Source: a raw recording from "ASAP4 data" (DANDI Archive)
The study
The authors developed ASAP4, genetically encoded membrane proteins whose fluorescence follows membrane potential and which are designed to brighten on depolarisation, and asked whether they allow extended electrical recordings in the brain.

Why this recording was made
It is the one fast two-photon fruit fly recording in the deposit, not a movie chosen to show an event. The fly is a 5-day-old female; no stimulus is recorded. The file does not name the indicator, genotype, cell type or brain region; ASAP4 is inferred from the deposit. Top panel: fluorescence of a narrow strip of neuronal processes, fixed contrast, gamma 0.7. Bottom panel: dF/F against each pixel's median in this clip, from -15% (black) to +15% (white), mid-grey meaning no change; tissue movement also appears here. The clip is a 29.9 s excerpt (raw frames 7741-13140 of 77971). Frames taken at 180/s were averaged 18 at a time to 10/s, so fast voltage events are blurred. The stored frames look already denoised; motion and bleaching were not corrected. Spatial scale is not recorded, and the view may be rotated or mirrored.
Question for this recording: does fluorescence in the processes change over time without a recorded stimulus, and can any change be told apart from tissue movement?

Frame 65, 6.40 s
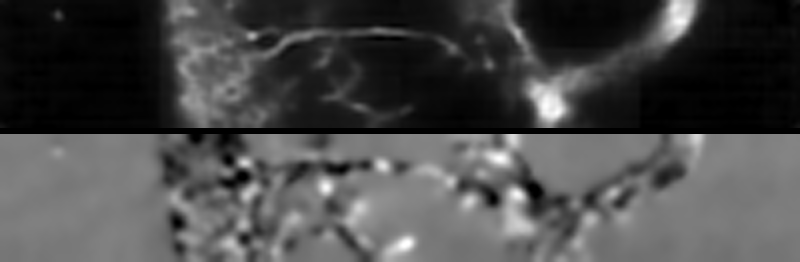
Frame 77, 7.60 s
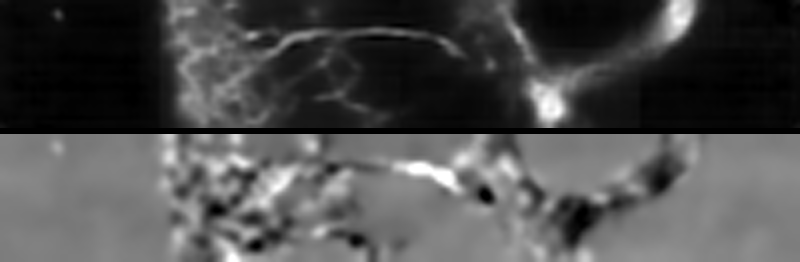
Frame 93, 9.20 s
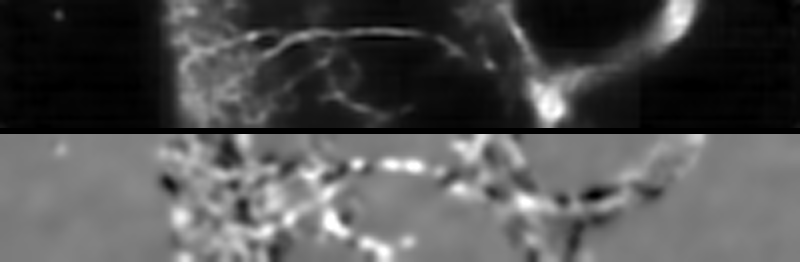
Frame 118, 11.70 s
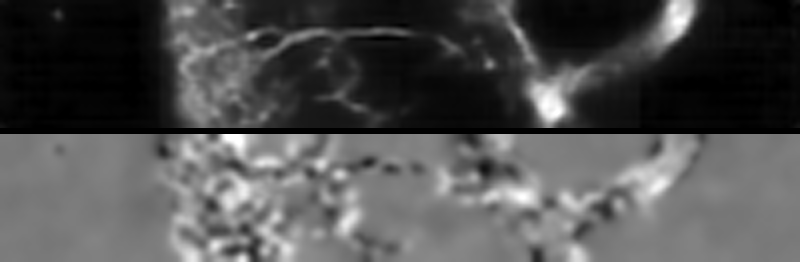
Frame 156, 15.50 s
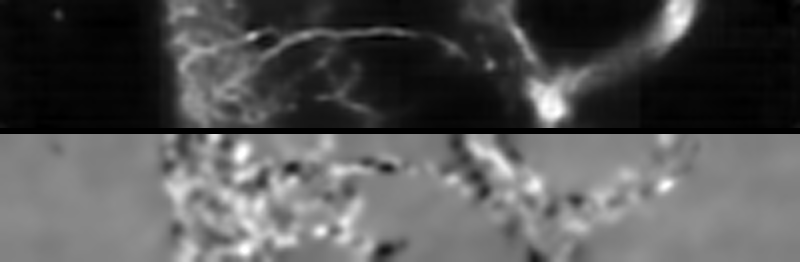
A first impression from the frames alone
Three shared dimmings with troughs about 10.6 s apart, no stimulus recorded. Seen: arbor and neurite dim together three times (troughs near 6.9, 17.5 and 28.2 s; arbor down about 12, 11 and 9%). Bright and faint branches lose nearly equal fractions, and position and sharpness hold. Established: synaptic input and intrinsic conductances can shift voltage without a stimulus, and ASAP4 dims on hyperpolarisation. Inference: recurring inhibition or lapses in excitation are possible; a body or haemolymph-pressure rhythm moving tissue or shading the arbor is an equally live cause. Three events do not establish a rhythm.

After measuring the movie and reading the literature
A dimming thrice crosses fly nerve branches
In 30 seconds of one fly recording, a patch of fine nerve branches dims by about a tenth three times, 10 to 11 seconds apart, each time starting near the top of the picture and reaching the bottom about half a second later; whether this is an electrical change in the cells or something moving across the light cannot be decided from this file.

What would decide the cause is missing: a voltage-insensitive label, body video, a stimulus log and the full recording. What follows is therefore firm on what is seen and open on why.

The fine arbor at the left, and the thin neurite leaving it, lose light three times in 30 s. The arbor falls about 12, 12 and 9%, with troughs at 6.9, 17.5 and 28.2 s, each dip about 1.0-1.3 s wide and some ten times the quiet variation. At each trough 96-99% of arbor pixels are below baseline. The first reader's observation holds in 3 of 3 events.

It is not sideways movement or simple defocus: gain falls to 0.92-0.93 with shifts of a few hundredths of a pixel and unchanged blur, and the arbor's edge and detail hold. Movement does exist: the bright arm drifts and its brightness follows its shift. It has its own dips, and does not dim at arbor events 2 and 3, though it does at event 1.

The first reader missed that the dimming travels. Upper rows fall 0.5-0.8 s before lower rows in 3 of 3 events. The order survives splitting the arbor, dropping rows and changing the smoothing; 15 injected synchronous dips show no such lag. Recovery has the same direction but is convincing in 1 of 3. A weak lag of the same sign also appears in one quiet stretch. At matching rows the neurite and lower branch fall after the arbor, so the front runs down and somewhat right.

Averaging 18 frames spans 0.1 s and cannot make one-second dips or half-second lags. The stored denoising could alter local detail and was not testable. The excerpt is about 7% of the recording, so the even spacing may be chance.

Inference: passive spread in one neuron would look instantaneous at this frame rate. Branches of several cells inhibited in turn, an ordered map crossed by an unrecorded stimulus, or something sliding over the light path all fit. Intervening tissue alters intensity even of inert proteins in larvae (PMC12214772). I put voltage at about 50% and shading or axial movement at about 35%.

The nearest result opened is slow spontaneous voltage switching in adult flies, with a GFP control (PMC6395010). Only the sweeping dip would be new, and the source paper could not be opened.

Next: row-resolved arbor traces from all 77,971 raw frames, testing intervals and direction; then an inert label with body video. Equal dimming of that label would end the voltage reading.

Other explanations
1. Shading or axial tissue movement, for example trachea, gut, fat or muscle sliding across the light path (about 35%). For: one direction in the image (down and somewhat right) across arbor, lower branch and middle patch; the right-hand arm does move; PMC12214772 reports spatially uneven intensity changes from deformation and intervening tissue, even in inert proteins. Against: no shift, no blur, arbor edge fixed, arm unaffected in events 2-3. A shadow need not shift or blur the arbor, so it is not excluded. Haze near the neurite changed -5.9, +0.7, -3.6%, too noisy to decide; a shadow should dim it too.
2. Unrecorded cyclic stimulus, for example a moving one crossing an ordered map (about 15%, within the 50%). For: similar intervals, constant direction. Against: nothing in the record; region unknown. 'No stimulus recorded' is not 'no stimulus'.
3. Spontaneous circuit inhibition or down-states (about 25%, within the 50%).
4. Inhibition linked to the fly's own movement (about 10%, within the 50%).
5. Non-voltage indicator change such as pH or metabolism (about 8%).
6. Denoising, laser or detector artefact (about 5%). A laser or detector drop should dim the arm too; it does not in 2 of 3. The denoiser itself was not tested: my injections came after it.
Remainder other. In-plane movement and simple defocus: rejected as sufficient.

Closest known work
Nearest: PMC6395010 (opened, passages read). Whole-brain ArcLight in adult flies shows slow spontaneous switches between up and down voltage levels in a nodulus and the opposite protocerebral bridge, in all flies examined, not seen in GFP controls; it also warns that movement can make slow fluctuations there. Same: slow, unstimulated voltage shifts in adult fly neuropil. Differs: steps rather than 1 s dips, named regions, GFP control. Left as new, if the present signal is voltage: brief dips that cross one arbor in a fixed order, 3 of 3.
PMC13724273 (opened, passages read): sleep-control dFB neurons alternate up and down states at 0.2-1 Hz. Same: spontaneous hyperpolarised states. Differs: faster; mostly GCaMP and patch clamp; no sweep in the passages read.
PMC10168698 (opened, passages read): serotonergic neurons in some areas inhibited during walking. Differs: calcium, whole brain.
PMC12214772 (opened, passages read): tissue movement changes the intensity of inert proteins in larvae; supports the artefact rival.
PMC13082015 (opened, passages read): ASAP4e response size only. PMC8637050 (opened, passages read): fly voltage imaging with drug stimulation; nothing like this in those passages.

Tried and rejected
In-plane shift and blur as sufficient cause; laser- or detector-wide dimming (arm spared in 2 of 3); repeated frames and saturation; bleaching (the dips recover).
Measurements against or not helping my reading: recovery order clear in 1 of 3; depths of middle patch and its delay suit a passing front as well as voltage; arm dims and shifts in event 1; haze control inconclusive; pattern correlation slightly lower at events; event maps correlate only 0.07-0.44, so no fixed set of strong or weak spots is claimed; top and bottom halves also show a weak 0.3 s lag between events (r 0.32), strong in one quiet stretch (r 0.64) but not consistent in the other, so part of the lag may not be special to the dips. Neurite tile fits rested on 3-8 tiles and were not used. Regularity cannot be tested with two intervals.

